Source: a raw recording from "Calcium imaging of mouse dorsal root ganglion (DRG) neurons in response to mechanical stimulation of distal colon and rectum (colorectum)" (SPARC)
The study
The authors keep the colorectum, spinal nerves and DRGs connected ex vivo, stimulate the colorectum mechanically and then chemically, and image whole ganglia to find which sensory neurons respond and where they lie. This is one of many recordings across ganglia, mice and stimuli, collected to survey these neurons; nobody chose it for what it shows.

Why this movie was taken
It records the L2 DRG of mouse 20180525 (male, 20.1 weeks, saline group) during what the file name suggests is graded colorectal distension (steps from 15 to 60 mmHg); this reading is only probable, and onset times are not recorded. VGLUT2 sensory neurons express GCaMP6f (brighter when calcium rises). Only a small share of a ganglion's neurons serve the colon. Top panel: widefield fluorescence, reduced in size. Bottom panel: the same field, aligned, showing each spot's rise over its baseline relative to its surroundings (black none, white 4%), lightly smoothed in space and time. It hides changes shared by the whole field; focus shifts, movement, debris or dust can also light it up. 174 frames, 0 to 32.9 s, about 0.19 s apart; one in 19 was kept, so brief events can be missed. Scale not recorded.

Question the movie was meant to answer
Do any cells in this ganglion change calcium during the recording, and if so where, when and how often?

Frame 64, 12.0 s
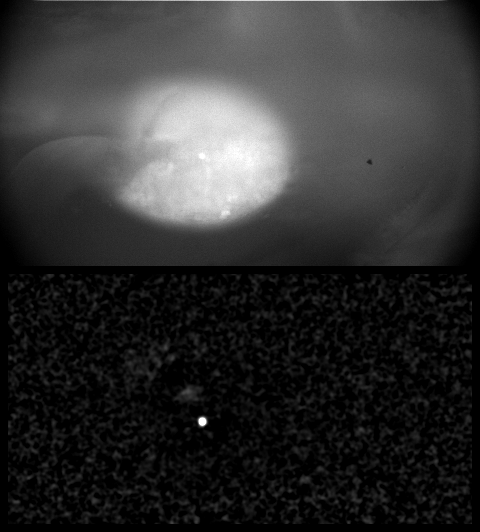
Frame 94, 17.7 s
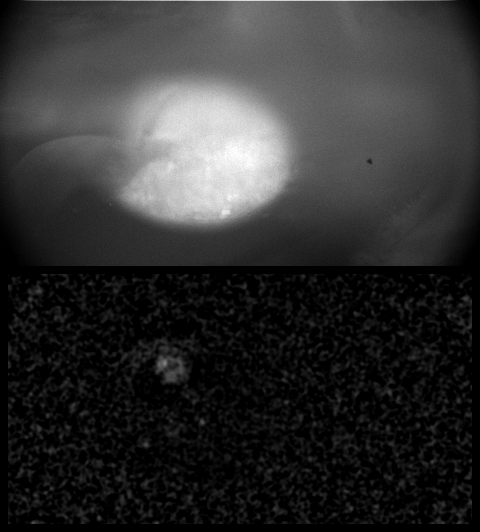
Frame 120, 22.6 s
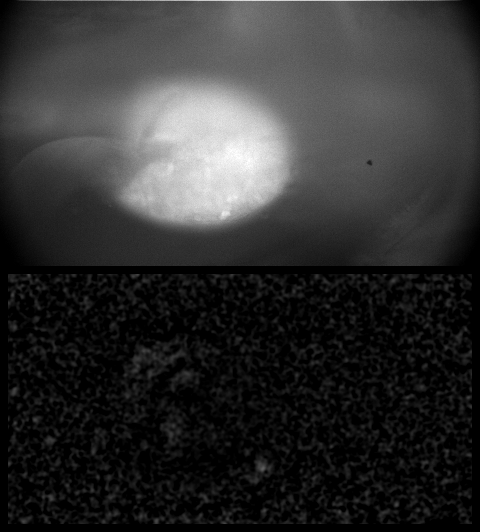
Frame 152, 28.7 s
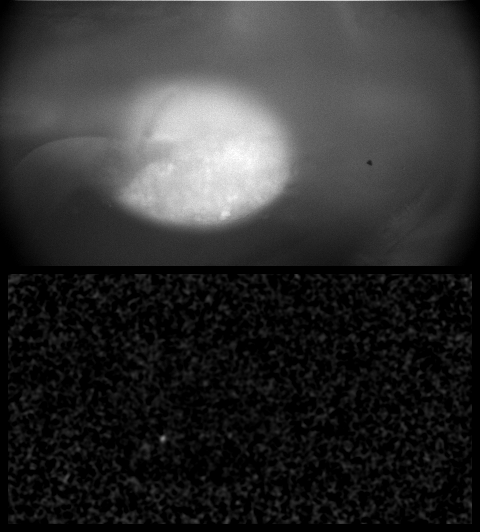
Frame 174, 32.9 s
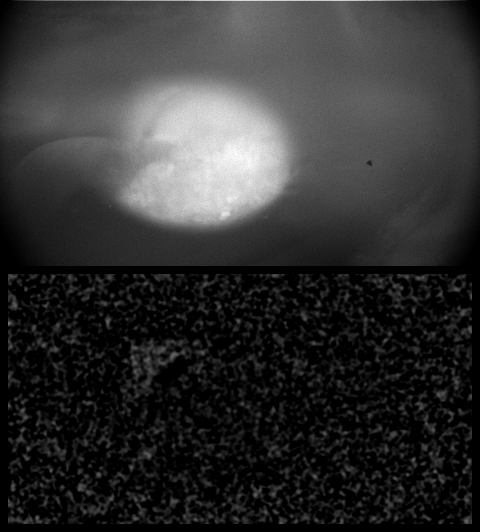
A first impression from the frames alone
One sensory soma changes from sustained calcium to separate small transients, then goes quiet as the first neuron resumes. Seen: the third soma is strongly raised from about 8 to 13 s. It then gives small, compact, in-place transients at about 14.6, 17.3, 19.1, 19.9, 21.5, 25.3 and 26.5 s, and is not clearly seen again. The first neuron returns at about 26.9 s, within half a second of the last transient. Known: GCaMP6f in a soma sums spikes fired close together and separates them when they are sparse. Inference: firing probably thinned from a dense bout to single spikes or doublets. Adaptation to held stretch, release of pressure, or a burst that runs down could all do this. The handover to the first cell may be chance, but alternation between the cells has not been tested.

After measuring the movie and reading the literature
Sensory neuron shifts from dense to sparse firing
One nerve cell body in a mouse sensory ganglion lights up strongly for about six seconds, then gives seven small separate flashes over twelve seconds and goes quiet, which most simply means that it fired fast and then only now and then.

What could not be tested comes first: there is no pressure log, no electrode and no recording without a stimulus. Firing and its cause are therefore inferred, for one cell in one movie.

What is seen is solid. Colon-sensing neurons are rare in a ganglion, and here one compact soma brightens from about 7.3 s, dips at 10.5 s and surges again to about +10% at 12 s. The plateau is two surges, and saturated pixels make its height a lower bound. Seven of seven listed transients follow, from 14.5 to 26.2 s, with jumps of 0.9-2.4%, against at most 0.49% in 53 quiet frames. A blind jump detector finds exactly those seven. Stricter smoothed peak detection finds five, because smoothing merges neighbours, and the 19.6 s event is the weakest.

Processing did not create them. They are in the raw panel, persist without registration, and survive half-sampling as seven and six of seven. They stay on the soma's footprint, and an early tissue step of 0.63 px had no effect. Of 540 grid spots, 22 others show repeated peaks, all in a blurred zone. Keeping one frame in 19 can still hide very brief events.

The firing reading is probable. The decay is about 0.5-0.6 s. The same laboratory showed that single spikes give separate transients up to 4 Hz, and sum at higher rates. Using the median event as a unit, the rate falls from about 3-4.5 to 0.3-0.9 per second. Against a precise spike count, the jumps are smaller than the 3% usual for one spike there.

The cause is open. Adaptation or the end of a pressure step is simplest; splanchnic muscular afferents adapt faster than pelvic ones. Brief contractions remain possible, because one transient follows a tissue step near 24.7 s, but overall locking is not shown (p = 0.13). In the shear movie of this ganglion the cell made 0 of 170 jumps above 0.9%, while a neighbour was detected. That is one short recording.

The handover to the first neuron fails. The cells overlap from 7.3 to about 11 s, and circular shifts give p = 0.41.

The sequence is not unique. In the five other movies, 5 of 21 active spots, about four cells in two movies, pass the same plateau-then-jumps screen. Some are repeated long rises, so they are candidates. The source paper treats dense distension responses and resolvable sparse spikes as separate cases; here one neuron shows both. That makes a tidy example of known behaviour, of low novelty.

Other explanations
1. Motion, focus or debris: about 3%. Against: fixed footprint, jumps persist unregistered, the early step has no effect. For: registration is translational only, and 22 other grid spots do show motion-zone peaks.
2. Brief mechanical events (contractions, valve steps) cause the small transients: about 25%. For: the 25.1 s event follows a field step near 24.7 s, two faint spots brighten near then, and the second surge meets a shift bump. Against: circular p = 0.13; the 14.5, 19.6 and 21.3 s events have no matching step.
3. Burst run-down unrelated to distension: about 25%. For: unlogged stimulus. Against: 0 of 170 jumps in the shear movie, but that is one 33 s recording.
4. Alternation or handover: under 5%. N1 r = -0.23, p = 0.41; N2 r = +0.13, p = 0.77. N1 and N3 overlap from 7.3 to about 11 s.
5. Excerpting: keeping 1 frame in 19 can hide brief events and blur intervals, but half-sampling still yields 7 and 6 of 7, so it did not create them.

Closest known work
Nearest: PMC6513768 (opened). Same laboratory, mouse line and graded distension; electrode with GCaMP6f shows separate transients up to 4 Hz and merging by 8 Hz. Left as new: only that one L2 cell shows both regimes in one recording.
- PMC7991386 (opened): same method including L2; describes distension and shear as separate regimes.
- PMC6288476 (opened at passages): review; splanchnic muscular afferents adapt faster than pelvic, and muscular afferents respond to contraction. Nerve-level evidence.
- PMC3791392 (opened at passages): calcium imaging of mouse rectal afferent endings under maintained stretch, not somata.

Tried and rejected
- Alternation between cells: not supported.
- Motion as source: not supported.
- Random spots: 27 of 258 showed at least one peak; on the full grid every spot with three or more, except N3, is in the blurred zone.
- Locking to displacement: p = 0.13, not shown.
- N3 in the shear movie: the peak detector gave 4 noise peaks of prominence above 1.3, so it is too loose there; the jump detector gave 0.
- Uniqueness: dropped, since other8 and other9 hold candidates.

